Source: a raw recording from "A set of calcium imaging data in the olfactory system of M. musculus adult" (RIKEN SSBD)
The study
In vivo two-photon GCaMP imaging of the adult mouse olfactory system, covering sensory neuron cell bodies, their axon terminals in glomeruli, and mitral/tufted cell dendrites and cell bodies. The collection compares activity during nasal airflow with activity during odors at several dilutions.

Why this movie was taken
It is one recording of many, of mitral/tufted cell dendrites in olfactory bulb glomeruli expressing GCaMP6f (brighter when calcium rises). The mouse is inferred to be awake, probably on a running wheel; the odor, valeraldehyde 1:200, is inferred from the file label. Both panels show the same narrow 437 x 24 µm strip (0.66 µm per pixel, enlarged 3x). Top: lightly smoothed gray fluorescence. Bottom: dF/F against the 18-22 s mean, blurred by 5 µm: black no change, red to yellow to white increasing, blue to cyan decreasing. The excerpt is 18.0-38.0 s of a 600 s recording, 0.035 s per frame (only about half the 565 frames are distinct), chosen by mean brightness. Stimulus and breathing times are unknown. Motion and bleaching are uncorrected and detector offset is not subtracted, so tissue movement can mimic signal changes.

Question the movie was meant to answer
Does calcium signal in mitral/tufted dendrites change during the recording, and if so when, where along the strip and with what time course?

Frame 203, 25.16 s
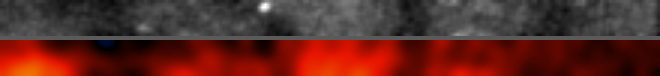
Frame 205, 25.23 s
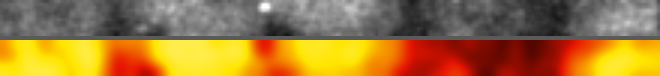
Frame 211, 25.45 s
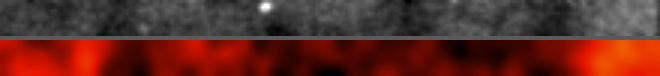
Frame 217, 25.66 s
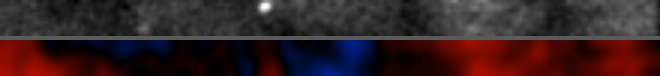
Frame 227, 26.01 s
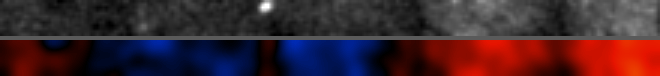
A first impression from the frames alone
Volley and later burst bracket a low state of about 10 s, possibly onset and offset transients. Frames: the spot-to-gap tufts fire strongly at 25.16-25.30 s, stay at or below their 18-22 s mean from about 25.55 s, then burst to about 40% at 35.45-35.52 s. The two events are roughly 10 s apart. Background: the study compares airflow with odor. Knowledge: sensory neurons also respond to airflow. Inference: a valve or flow change at stimulus onset and offset could excite these airflow-sensitive glomeruli mechanically, with odor-related suppression between. A rebound after suppression or two deep sniffs would look the same. Stimulus times are unknown and the sequence occurs once.

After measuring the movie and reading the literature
Odor probably quiets two glomerular regions, then they rebound
In one recording from a mouse probably smelling an odor, two neighboring patches of smell-relay neurons flashed briefly, stayed unusually quiet and steady for almost ten seconds, then became active again just after another patch, which had stayed active, dipped.

What could not be tested comes first: there are no valve or sniff traces, no other trials and no other movies. Everything below rests on one sequence.

Mitral and tufted cells send dendrites into glomeruli, where odor signals arrive from the nose. At 25.2 s four of five regions along the strip brighten together for about 0.2 s. Two of them, on either side of the bright spot, then stay below their earlier mean for 9.54 s without a break; before, they never did so for more than 0.96 s. They also become steadier. At about 35.4 s both rise again, about 10.2 s after the first volley. The pattern fills 58 of 60 tiles in these two regions and none of 69 tiles in the other three.

Excerpting or imaging faults are unlikely causes. The excerpt was chosen for its brightest moment, which selects the volley but not the low state or the second burst. The low state survives three baselines. Tissue drifts by about 2 um, but later, and could add only about 5 points to the decline. Focus is unchecked.

The idea of stimulus start and end is plausible, but its mechanical version is not favored: the right end joins the first volley and not the second, and the spatial profiles correlate only 0.12. The far-left region, highly active throughout, falls 0.2-0.35 s before the late burst. This fits an odor that excites some regions and suppresses others, which rebound when drive fades.

Three measurements speak against a tidy story. Three regions were already raised about one second before the volley, so something may have begun earlier. The left region recovers to about +80% after its dip. And its five next largest falls were not followed by a comparable burst, so direct release from that region is not supported in general.

Sniffing is the strongest rival. Awake mice sniff harder at odor start and end, which alone can look like an offset response. Breathing could not be recovered from the pixels. Both causes may combine.

The kind of event is known. Suppression during odor followed by rebound is reported in awake GCaMP6f mitral/tufted glomeruli, sniff bursts around 10 s odors likewise. The source paper could not be read. What might be new, the volley before suppression and the order at the end, is n = 1.

The deciding test is to align all trials of the 600 s recording to valve and sniff traces, vary pulse length, and switch blank air.

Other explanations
Shares refer to the main cause of the late burst.
1. Sniff bursts at odor onset and offset, with suppression between. For: awake mice sniff faster and larger in the first 2 s after odor start and end, which alone can give an apparent offset response; the pre-onset rise in A, B and C fits a breathing change. Against: the burst omits D and L; D events at 20.1 and 33.4 s have no B counterpart. About 27%; may combine with rebound.
2. Valve or airflow change exciting airflow-sensitive glomeruli at both ends (the first reader's version). For: the dataset concerns airflow. Against: different regions in the two events and L falling 0.2-0.35 s before B rises. A sustained flow change is not excluded. About 8%.
3. Arousal, running or breathing state unrelated to the stimulus. For: nothing recorded excludes it; A, B and C change before 25.2 s. Against: spacing near 10 s, opposite signs in neighboring regions. About 8%.
4. Motion, focus or illumination. Against: steady spot, spared C, late drift, shift test. Focus untested. About 2%; may add about 5 points to the later decline.

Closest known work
NEAREST: PMC13066794 (opened, passages read): awake mice on a wheel, GCaMP6f in mitral/tufted dendrites, constant air stream, 5 s odors. Glomeruli suppressed during odor are activated afterwards; ON and OFF sets are anticorrelated, in 7 mouse datasets. Same: suppression then rebound, different regions at start and end. Differs: other odors, wide field, 73-318 glomeruli per session. What is left as possibly new here: the brief volley in regions then suppressed, the steadiness of the low state, and the L-before-B order, each n = 1 and not searched exhaustively.
PMC3610170 (opened, passages read): awake, mitral/tufted GCaMP2, 10 s odors including valeraldehyde 1:100; larger, faster sniffs at onset and offset. Differs: slower indicator, wide field, sniff recorded.
PMC11908152 (opened, passages read): excited and suppressed glomeruli in one field, awake, GCaMP6f. Focus is concentration.
PMC3578271 (opened, passages read): OFF responses whose latency follows odor duration, the test needed here. Different cell type.
PMC13116878 (abstract only): basal glomerular activity partly airflow-driven.
PMC8007577 (abstract only): sensory neurons sense air pressure.

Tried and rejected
Motion or focus as cause: spot tracking by centroid and by template, image-shift test, pre-onset regression (at most 18% of variance, in B and C). Illumination flash: steady spot and spared C. Choice of baseline: low state survives three baselines. Spectra: peaks of 2.5-6 Hz differ between regions, no breathing time recovered. Row-by-row onset in frame 203 not used, since scanning and smoothing can produce it. Alternate-frame interpolation: no evidence. Correlations among A, B, C and D rise to 0.6-0.7 in the low state, but slow decline and a common drop near 28.9 s contribute; not interpreted. L-to-B release as a general rule: not supported by 5 other L falls.

